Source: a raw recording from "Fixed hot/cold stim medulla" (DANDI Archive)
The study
Live larval zebrafish are imaged by two-photon microscopy while the water flowing past them is warmed and cooled, to ask how neurons of the medulla represent hot and cold stimuli.

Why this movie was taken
It is one of many recordings; optical planes were recorded one after another, each during its own run of the same temperature sequence. This is plane index 2 of fish 88 (6 days old, nac -/-; Elavl3-H2B:GCaMP6s), aimed at the medulla; neighbouring regions may be included. The indicator is in neuronal nuclei: each small spot is a nucleus, brighter when its neuron is active. One grey panel, 171 frames, each a 6.3 s average (15 raw frames), 0-1068 s; 0.893 µm pixels. Approximate water temperature: 24.8 °C at start; cooling to 18.8 (29-78 s); warming to 25.1 (78-102 s), 30.6 (136-160 s) and, after a dip to 28.7, 33.7 (195-215 s); near 32.3 until 319 s; cooling to 18.3 (319-412 s); warming to 25.1 (498-539 s) and 32.0 (625-654 s); cooling to 25.4 (742-806 s) and 18.4 (868-920 s); warming to 29.0 (970-1005 s); cooling to 25.1 (1018-1050 s); warming to 30.4 by 1068 s. Fixed contrast, light smoothing, no motion or bleaching correction; focus may drift, fast events are averaged out, and orientation may be rotated or mirrored.

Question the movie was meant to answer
Does nuclear fluorescence in this plane change with water temperature, and if so where and when?

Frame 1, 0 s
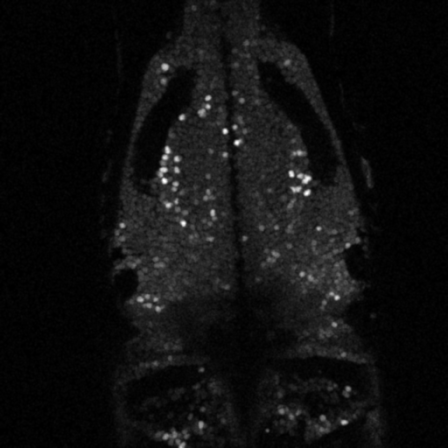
This optical section cuts through the hindbrain of a 6-day-old zebrafish. The narrow end is probably the caudal medulla tapering toward the spinal cord, and the broad opposite end probably reaches cerebellum or midbrain. Densely packed neurons fill both halves of the medulla, separated by a dark midline. The long nucleus-free bands along each side are probably neuropil, where axons and dendrites meet and few cell bodies lie.

In larval zebrafish, warming and cooling are sensed largely by trigeminal and other somatosensory neurons, whose axons carry the signal into the hindbrain. Medullary circuits can then turn it into changes in swimming. When a neuron fires, calcium enters and spreads to the nucleus, where H2B-GCaMP6s brightens and then fades over seconds. The experiment asks which neurons follow heat, cold or the change itself.

The water is now near 24.8 °C, before the first cooling. Most nuclei are dim, while a bright minority clusters on both sides just medial to the neuropil bands, with others near the midline and at the rostral end. The roughly paired clusters suggest matching populations with tonic activity, but strong indicator expression or a response to scan onset could also explain them. One frame cannot link any of them to temperature.

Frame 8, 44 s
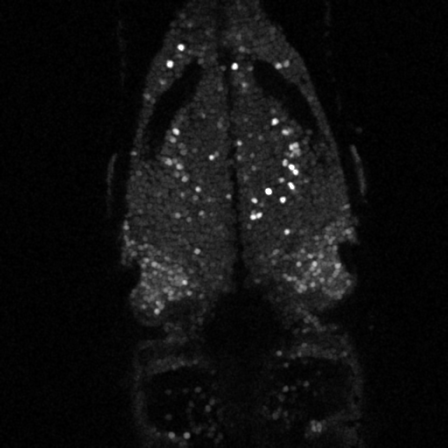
A large bilateral population of neurons at the broad, probably rostral, end of the hindbrain has become active as the water cools. Their nuclei, clustered laterally beside the notches in the brain's edge, are dim at 25 s, begin to brighten around 31 s and keep rising through 44 s. Cooling starts at 29 s, so cold or falling temperature is a plausible drive, though one ramp cannot separate those two or exclude coincidence. The gradual rise could combine the progressive cooling with slow nuclear calcium and indicator kinetics. A general effect of cold on the indicator should brighten all nuclei, yet most of the medulla stays dim. These cells may be rostral hindbrain or cerebellar neurons.

The strongly bright medullary neurons, mostly on one side, were already bright by 25 s and change little, so cooling did not recruit them. Most differences from the first frame arose before cooling, when the neuropil outlines also shifted, so the optical plane moved and the initially paired clusters cannot be followed reliably.

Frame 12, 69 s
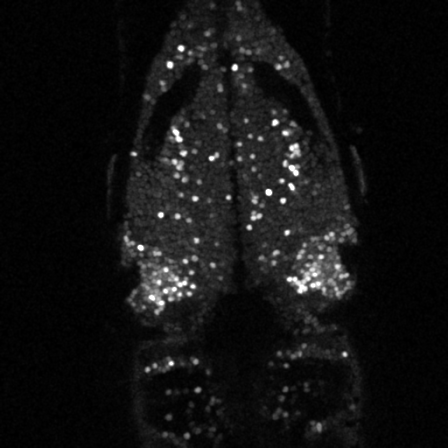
Cooling toward 18.8 °C is now accompanied by activity across much more of the hindbrain. The rostrolateral populations keep brightening on both sides through 69 s, with many individual nuclei now standing out. This sustained rise argues against a brief response to cooling onset alone, but cold level, continued cooling and calcium build-up in the nucleus still cannot be separated.

Scattered medullary neurons join at different times. One lateral neuron switches on sharply by 63 s, and several small nuclei near the caudal ends of the neuropil brighten on both sides by 69 s, as does a row of neurons at the rostral end, possibly midbrain. Staggered onsets could reflect different cold thresholds or later relays; the late group might instead accompany swimming, which is not shown.

Other neurons dim, including one beside a newly active cell while their neighbours stay in place, and many already-bright cells change little. This mixture favours selective activity over a uniform effect of cold on the indicator.

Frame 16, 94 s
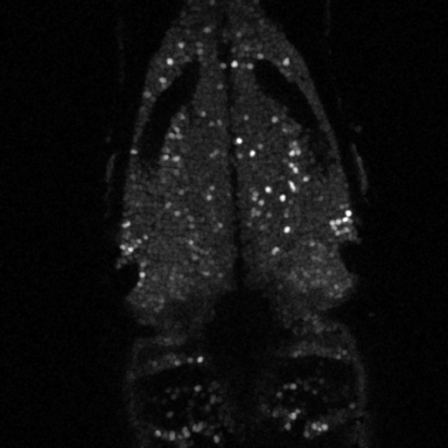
The rostrolateral population switches off as the water rewarms. Its neurons stay bright on both sides through 82 s, fade by 88 s and are nearly at background by 94 s, so their firing probably fell soon after warming began at 78 s. If the ramps are roughly linear, the water is near 23 °C now, much as at 44 s, when these cells were brightening. Nuclear calcium lag would leave them brighter during warming, so falling temperature, or adaptation, contributes beyond cold level alone.

Many medullary neurons dim too, more on one side, where tissue shift may exaggerate the loss. Two paramedian neurons that brightened by 82 s and a few lateral ones stay bright, so the decline is selective.

Small groups just caudal to both notches stand out by 94 s, as do rostral, possibly midbrain, neurons. These may be warming-responsive, but a changed optical plane could have brought some of them into view, and one ramp cannot establish the link.

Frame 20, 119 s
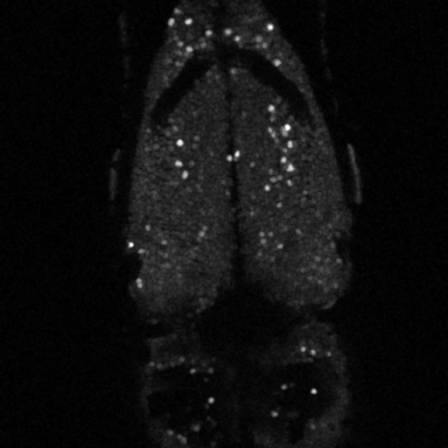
The section is sliding to a different depth of the hindbrain as the water reaches about 25 °C and holds there, so most changes here probably reflect which neurons are in focus rather than their firing. The neuropil bands shift progressively caudally until they nearly meet across the midline, the lateral notches change shape, and the rostral, possibly midbrain, tissue is replaced too. This continues after warming ends at 102 s; slow thermal movement of the preparation or muscle relaxation could cause it.

The groups just caudal to the notches fade from 101 s and are largely gone by 113 s, along with the two paramedian neurons. Because they vanish as the plane moves, my earlier suggestion that these groups respond to warming is weakened.

A column of bright neurons medial to one neuropil band persists, although individual members change. A midline pair emerges at 113 s and brightens by 119 s, through activity or focus. The rostrolateral territory stays dim, compatible with cold-related neurons remaining quiet, but those cells may no longer be in the plane.

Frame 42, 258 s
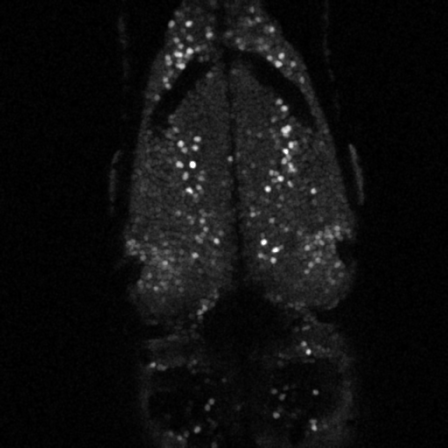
Heat now appears to recruit two sets of hindbrain neurons with different time courses. Although the plane slides away from about 163 s and returns by 207 s, the neuropil outlines at 119, 214, 232 and 258 s match closely, so these moments can be compared. By 214 s, as warming to 33.7 °C ends, more neurons are bright in the medial columns on both sides, and many remain bright at 258 s with the water near 32 °C. Sustained firing driven by warmth would fit, as would slow arousal.

A compact band beside and medial to each notch flares at 220 s, at the 34 °C peak, stays bright to 232 s and fades mostly by 245 s while the water is still hot. It lies roughly 20 µm caudal to the centre of the cold-activated rostrolateral patches, which stay near background, so it is probably a separate heat-activated population that adapts, or one driven by a swimming bout.

A few lateral neurons on both sides flash briefly at 126 s, in steady 25 °C water, so temperature change is not needed to activate such cells. The midline pair dims by 163 s and is faint by 258 s, possibly suppressed by heat or drifting out of focus.

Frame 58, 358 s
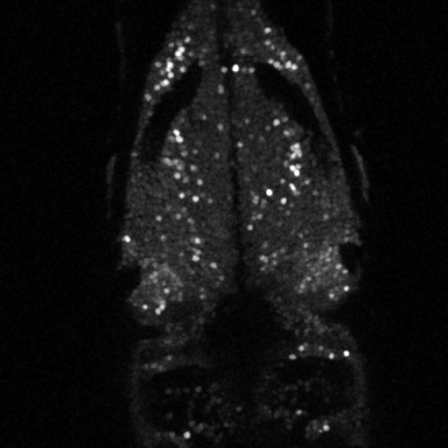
The heat-associated activity mostly persists while the water stays hot: from 258 to 308 s the plane is steady and many neurons in the medial columns remain bright. Extra neurons in these columns and farther rostrally, on both sides, brighten at 276-289 s and partly fade by 308 s. Temperature is nearly constant then, so internal state, a swimming bout or spontaneous firing is a likelier cause. A stronger burst sweeps both columns and caudal neurons at 320 s, more on one side, and fades over the next 6-13 s. It falls at the start of cooling, but the slight smearing suggests that the fish moved, so a struggle could explain it as well.

The rostrolateral territory is dim at 339 s, 20 s into cooling, but brightens on both sides from about 352 s and clearly by 358 s, when the water is probably near 26 °C. This repeats its rise in the first cooling, but at a warmer temperature, which favours falling temperature over a fixed cold threshold.

That evidence is weak, however, because the neuropil bands lengthen and separate between 339 and 358 s, the reverse of their movement during warming, suggesting temperature-dependent tissue movement. The bright row now bridging the caudal midline may simply have come into focus, and loss of some heat-active neurons is equally ambiguous.

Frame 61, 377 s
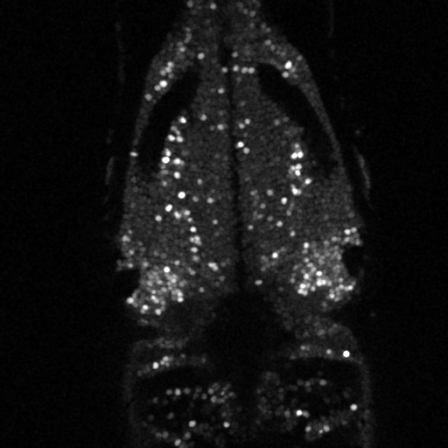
The rostrolateral population becomes much more active as the water keeps cooling, probably to about 23-24 °C if the ramp is roughly linear. Its nuclei brighten steadily on both sides, with no sudden step, and by 377 s many stand out individually. The neuropil outlines are still shifting slightly up to 371 s but match closely from 371 to 377 s while these nuclei keep brightening, which is better evidence of activity than the rise at 358 s. Recruitment during both long coolings strengthens the link to falling temperature or cold. Such dense packing would suit cerebellar granule cells, but their identity is a guess.

Medullary neurons change more individually. Two cells beside the midline become bright one after the other, at 364 and 371 s, and a chain in one medial column brightens, while a paramedian neuron on the other side fades; refocusing may contribute to each of these. The clusters lateral to the caudal neuropil dim on both sides; loss of warm drive or adaptation is possible. Midbrain-like rostral nuclei also brighten.

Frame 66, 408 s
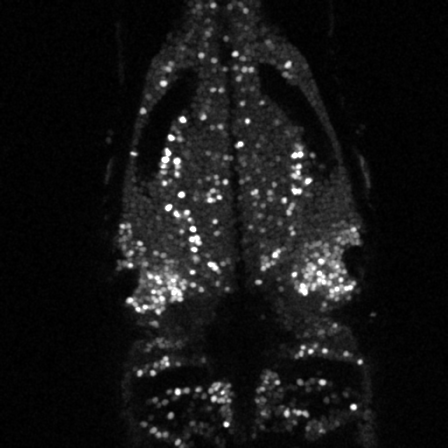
Continued cooling, probably from about 24 to 19 °C if roughly linear, recruits neurons well beyond the rostrolateral population, which remains strongly active on both sides. Rostral, possibly midbrain, clusters flanking the midline and a nearby lateral row brighten progressively through 408 s. A small paramedian medullary group on one side emerges at 383-390 s and stays bright, and several caudal midline neurons become prominent by 402-408 s. This spread resembles the late phase of the first cooling, so different cold thresholds, network relay or swimming remain possible.

The neuropil outlines barely move, making activity likelier than refocusing. The lateral caudal clusters dim further on both sides, and a bright rostral neuron fades gradually while neighbours brighten, which argues against a uniform cold effect on the indicator.

The medial columns remain bright near 19 °C, so heat is not needed to keep them active. The plane has moved far since the hot hold, however, so these nuclei cannot be matched with the heat-active ones: some may be tonically active, and cold may recruit others.

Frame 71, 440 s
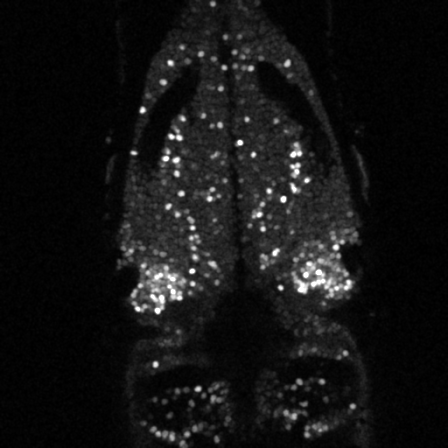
The rostrolateral population keeps firing after cooling ends at 412 s, with the water probably still near 18 °C. Its nuclei remain bright on both sides at 440 s, about 28 s later, whereas they faded within roughly 16 s of the first rewarming. Indicator lag alone is therefore unlikely to explain this, so my earlier preference for falling temperature over cold level was too strong: sustained cold probably also drives these cells, or circuit activity outlasts the ramp.

Elsewhere activity thins out. The medial column on one side dims progressively, mostly by 440 s, and the rostral, possibly midbrain, clusters flanking the midline and the nearby lateral rows fade from about 427 s. Adaptation, or less drive once temperature stops falling, would fit. A few paramedian neurons on the other side instead brighten from 427 to 440 s, as does one isolated cell medial to the rostrolateral patch. Slight refocusing could account for some of these exchanges, especially rostrally, where neighbouring nuclei are replaced.

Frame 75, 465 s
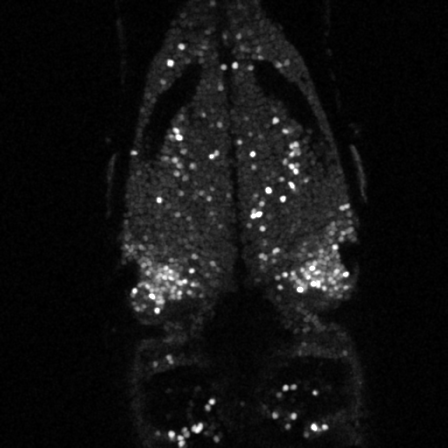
The rostrolateral population remains active on both sides about 53 s after cooling ended, with the water probably still near 18 °C. This adds weight to sustained cold drive, or lasting circuit activity, over a response only to falling temperature. Its membership is changing, though: the brightest nuclei on each side are gradually replaced and the patches spread medially, while the tissue around the notches and rostral hindbrain changes outline. Slow movement of the optical plane therefore probably explains much of the exchange, although neurons could also be taking turns firing.

Medullary activity becomes more one-sided. One medial column keeps losing its rostral chain, nearly gone by 459-465 s, while on the other side the column largely persists and a few paramedian neurons brighten, in place among steady neighbours, which favours real activity. The isolated cell medial to the rostrolateral patch fades by 452 s, so its recruitment was brief or it left focus. The rostral, possibly midbrain, clusters thin further; adaptation would fit, but refocusing is equally likely there.

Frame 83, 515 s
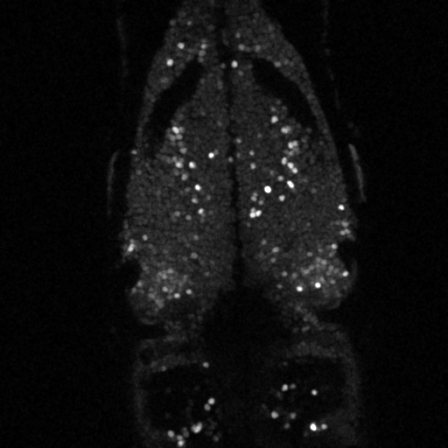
The rostrolateral population shuts down as rewarming begins. Its nuclei stay bright on both sides through 496 s, 84 s after cooling ended, which argues for sustained cold drive. They then fade together by 509 s and are mostly dim by 515 s, with a few cells on one side still bright. The brain outlines barely move and many medial-column neurons stay bright, so refocusing or a uniform loss of indicator signal is unlikely. If the ramp is roughly linear, the water is only near 21 °C, colder than when these cells were recruited during cooling. Both cold level and direction of change therefore seem to matter, perhaps through warming-evoked inhibition or a sharp loss of cold input.

Small groups just caudal to both notches brighten by 509-515 s, as they did in the first rewarming. With the plane steadier this time, I was probably too quick to discount a warming response there. Several paramedian neurons on the quieter side also switch on by 515 s, possibly driven by warming.

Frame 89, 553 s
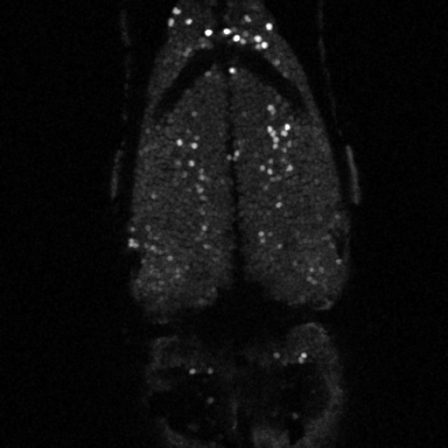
The rostrolateral population completes its shutdown as the water warms toward 25 °C: the patches on both sides are largely dim by 521 s and nearly quiet at 528 s, apart from one nucleus that brightens briefly. The neuropil outlines hold still until then, so this is probably a real fall in firing, consistent with losing cold drive or with warming-evoked inhibition. A trio of paramedian medullary neurons also dims gradually, while the nearby medial column stays bright.

My warming reading needs tempering: the group caudal to one notch already fades by 528 s, and one newly active paramedian neuron is quiet by 521 s. Their responses were at best transient.

From 534 s the plane moves again, and the neuropil bands join across the midline by 540 s. The bright caudal neurons that appear with this shift, and the midbrain-like cells that vanish, cannot be read as temperature responses. A similar shift during the first rewarming supports thermal movement of the tissue or mount.

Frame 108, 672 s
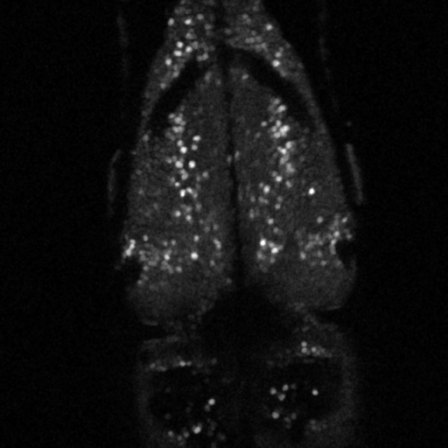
Reheating recruits a broad hindbrain response, which strengthens the case for heat activation. Activity stays sparse in both medial columns through 616 s, near 25 °C. The neuropil bands separate between 591 and 616 s, so the loss of the bright caudal row is probably refocusing, and this movement without a temperature change weakens my purely thermal explanation.

At 635 s, about 10 s into warming, scattered lateral medullary neurons light up on both sides; most are quiet again by 641-653 s. The section shifts slightly at that moment, and lateral neurons flashed in the same way at 126 s in steady 25 °C water, so a swimming bout or refocusing is as likely as a response to rising temperature.

Bands of neurons beside and medial to both notches follow by 653 s, near 32 °C, and strengthen by 666 s, repeating the first heating. Between 666 and 672 s both medial columns and many caudal neurons then brighten all at once. Such an abrupt, widespread rise, with slight smearing, points to a bout of movement or arousal rather than slow build-up. The midline pair fades again, consistent with suppression or defocus.

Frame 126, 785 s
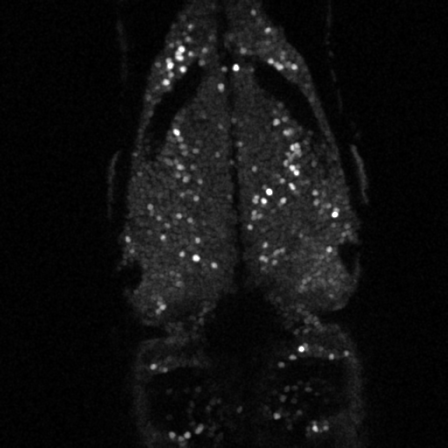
The heat-recruited response partly adapts in steady heat and fades further as cooling begins. The surge in the medial columns falls back by 691 s while the water stays near 32 °C, and the bands around both notches dim too, so some of their drive follows warming or a brief arousal. Many notch neurons remain weakly active through 729 s, then decline gradually to near quiet by 766 s. Matching neuropil outlines make this probably a real loss of firing, consistent with losing warm drive, although the decline began before cooling.

The largest event is a burst at 741 s, as cooling starts: both medial columns and many caudal neurons brighten together within one frame, then mostly fade by 748-754 s. A weaker burst at 773 s, partway through cooling, includes lateral neurons. The 741 s burst resembles those at 320 and 672 s, and swimming or arousal could explain them all.

Much of the medial columns persists, so those cells depend less on heat. One lateral medullary neuron brightens from 748 to 785 s. The faint rostrolateral patches at 785 s are less certain, because the neuropil bands separate again and new caudal midline nuclei appear, as in the previous cooling. The midline pair stays visible through the hot hold to 766 s, so my suggestion that heat suppresses it is weakened.

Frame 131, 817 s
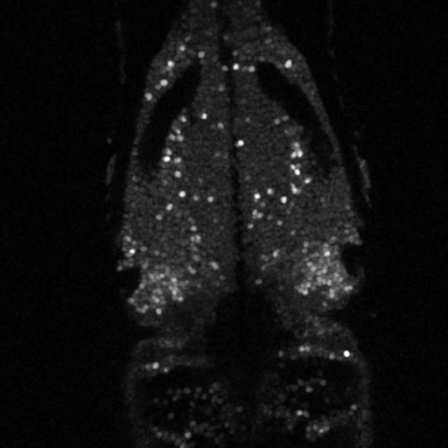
The rostrolateral population is recruited on both sides for a third time as the water cools, though only to about half of its rise in the first cooling. Its nuclei form faint patches at 785 s, when a roughly linear ramp puts the water near 27-28 °C, and become dense and clearly active by 804-810 s, near 25.4 °C. After earlier warming to 25 °C these patches were nearly quiet, so recent cooling, rather than absolute cold, is probably the main trigger here. Most of the rise, at 785-804 s, coincides with shifting neuropil and notch outlines, so refocusing contributes; from 804 to 817 s the plane looks nearly steady and the nuclei brighten only slightly more. Activity outlasting the ramp by about 11 s could be calcium lag or maintained firing.

The clusters lateral to the caudal neuropil dim on both sides, through lost warm drive or defocus. The lateral neuron I suggested cooling had recruited fades by 798 s, so its response was brief or it left focus. One paramedian neuron brightens sharply at 817 s among stationary neighbours, which favours real firing.

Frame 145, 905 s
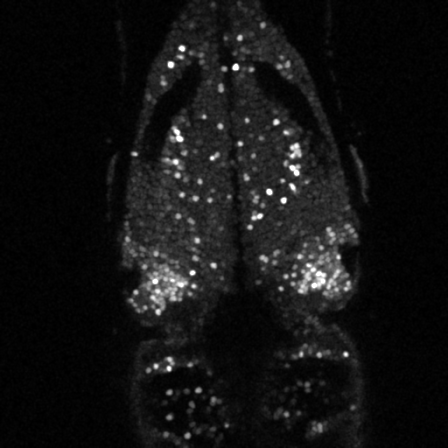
The rostrolateral population relaxes during the pause near 25.4 °C, then is recruited again by the next cooling. Its nuclei dim on both sides from 829 to 861 s without going silent, brighten by 873 s, only about 5 s into the new ramp, and shine strongest at 905 s, when the water is probably near 20-21 °C. Dimming at nearly constant temperature, followed by rapid recovery, supports a strong response to falling temperature that adapts, on top of weaker maintained drive. The neuropil outlines drift slowly during the pause, so slight defocus could exaggerate the dip, but one medial column stays sharp and bright throughout, so overall signal loss is unlikely. The recovery at 873-880 s is firmer, because the outlines are then nearly steady.

A pair of paramedian neurons emerges by 873 s and brightens by 892 s, and one across the midline switches on by 892 s. By 905 s more scattered medullary, caudal and midbrain-like neurons have joined, resembling the late spread in earlier coolings. Another paramedian neuron was already brightening during the pause, so cooling did not start its activity.

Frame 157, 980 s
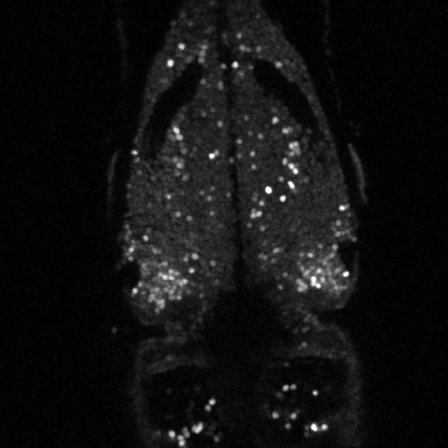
The last stretch of cooling recruits a broad network that then adapts in steady cold, while the rostrolateral population holds out until rewarming. By 917-930 s, as the water reaches 18.4 °C, paramedian neurons on both sides, a chain running toward the rostrolateral patch on one side, and many caudal and midbrain-like neurons are bright. The medullary ones thin from 942 s and most of the chain is dim by 967 s, still in the cold, so their drive probably follows falling temperature or a brief arousal.

The rostrolateral patches stay active through 967 s, about 47 s after cooling ended, then dim sharply on both sides by 980 s, 10 s into warming, again supporting sustained cold drive that warming removes.

One paramedian neuron does the reverse, weaker around 930 s and bright again by 967 s. Isolated neurons beside the notches also brighten by 955-967 s, before warming, so warmth did not start them. Changing notch and rostral outlines make refocusing possible there and for the midbrain exchange.

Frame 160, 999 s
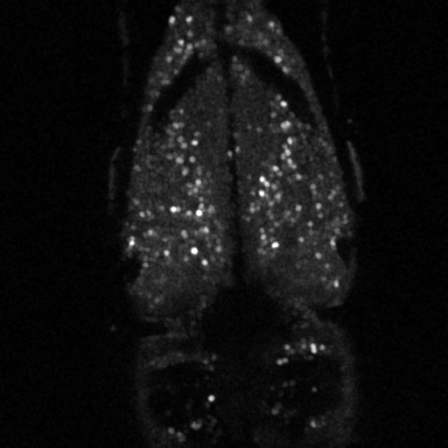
The rostrolateral population shuts down on both sides as rewarming passes from about 19 °C to 24 °C (assuming a linear ramp). Its nuclei, already dimmer at 980 s, lose most of their signal by 986 s while the neuropil outlines barely move, and are nearly quiet by 993 s. This third clear shutdown on rewarming strengthens the case for warming-evoked inhibition or loss of cold drive. A paramedian pair fades alongside.

A group just caudal to one notch brightens at 986-993 s, as in earlier rewarmings, supporting a warming response. Several medullary neurons medial to that notch appear by 993 s and brighten in place by 999 s, so some are probably warming-recruited.

A wider spread through both medial columns appears abruptly between 993 and 999 s, much like the bursts at 672 and 741 s, so swimming or arousal could be behind it. It is also less certain as a warming response because the neuropil bands now nearly meet across the midline, showing that the plane has shifted again, so recruitment and newly focused cells are mixed, as they are in the midbrain-like row.

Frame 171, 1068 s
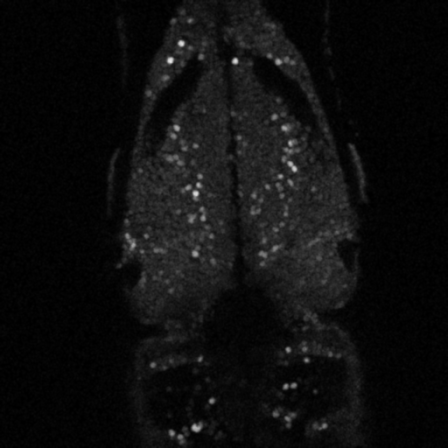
Warming briefly engages the scattered medullary neurons, then activity passes to the bands beside and medial to both notches. The scattered cells are mostly dim by 1011 s, near 29 °C, as the bands light up before cooling starts at 1018 s. Many band nuclei match those active in the previous heating, which supports a heat-recruited population, slower than the scattered cells. The bands peak near 1024 s, about 6 s into cooling, then fade through 1049 s, so calcium lag or slow recruitment probably carries them past the end of warming.

The rostrolateral patches respond little to this cooling from 29 to 25 °C. A few nuclei brighten on one side from 1024 to 1043 s, next to the fading band, while the other side stays near background, and both are quiet by 1062-1068 s. Earlier cooling to the same temperature recruited them clearly, so a short cooling may not be enough; the shifted plane may also miss some of these cells.

Parts of both medial columns dim gradually, then reappear at 1068 s. Because the neuropil bands separate again and the midline pair vanishes, refocusing may explain that return as well as warming.

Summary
Temperature signals, probably from trigeminal and other somatosensory neurons, appear to engage distinct hindbrain populations. The most consistent is a bilateral rostrolateral group, perhaps cerebellar granule cells. It brightened in the four coolings that reached about 25 °C or below before the last minute: from 31 s, 346-390 s, 785-817 s (about half as strongly as in the first) and 873-930 s. It stayed active for up to 84 s of steady cold (412-496 s), declining slowly after 433 s, and dimmed during the 25.4 °C pause (829-861 s). It shut down in all three rewarmings from cold: 82-94 s, 496-528 s and 974-993 s. The last cooling (1018-1050 s, from 29 to 25 °C) hardly recruited it, and the small coolings within the first heat period did not. Falling temperature plus a sustained cold drive would explain most of this.

Heating recruits a separate band beside and medial to each notch, just caudal to those patches (220-239 s, 653-685 s, 1011-1030 s). Scattered medullary and midbrain-like neurons joined late in the longer coolings. A core of medial-column neurons stayed bright throughout, probably tonically active, but more joined at both extremes. Brief medulla-wide bursts (320, 672, 741 and 999 s) look like swimming or arousal. Repeated shifts of the optical plane limit cell-by-cell tracking.

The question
The movie answers partly: yes for the rostrolateral hindbrain and the notch bands, less surely for the rest of the medulla. Rostrolateral nuclei are dense and bright in cold at 465 s, only faint during cooling at 785 s and nearly quiet in warmth at 1068 s. The best evidence comes where outlines match closely: quiet at 25 s but bright at 69 and 496 s, rising at 371-390 s, and falling at 496-515 s and 974-986 s. The notch bands flare at 220-232 s with outlines equally steady. In the medial columns about 55 nuclei stand out in each hot hold (302 and 729-735 s), against 22-24 at similar outlines in 25 °C water. Overall tissue brightness does not decline, so bleaching is not the cause, but many differences between 0 s and later frames reflect refocusing. Swimming is not recorded, so temperature cannot be separated from behaviour.

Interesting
1. Rostrolateral activity depends on thermal history: it is clearly raised near 25 °C after cooling (810-817 s) but nearly quiet near 25 °C after warming (528 s), and almost silent in the brief last cooling to 25 °C. This could reflect rate coding, adaptation, slow integration or warming-evoked inhibition. I am fairly confident of the first contrast, not the mechanism. Matched temperatures approached from both directions at several rates, with volumetric imaging and inhibitory blockade, would test it.

2. Cold and heat recruit neighbouring but largely separate groups around the notches: the bands of 220-232 s share no more nuclei with the cold patches than chance, whereas the bands of the last two heatings share about two thirds. This could be a local map of hot and cold inputs, though plane shifts also reduce overlap. Confidence is moderate; volumetric imaging of the same nuclei through both extremes would test it. Scattered lateral neurons preceded the bands at 635 and 999 s, but different nuclei lit up each time and similar ones flashed at 126 s in steady water, so I no longer read them as a warming signal.

3. Medial-column activity became one-sided during steady cold (440-465 s). This could reflect a turning bias or lateralised state, but a tilted plane could mimic it. Confidence is low; repeated cold holds with volumetric imaging and tracked tail direction would test it.

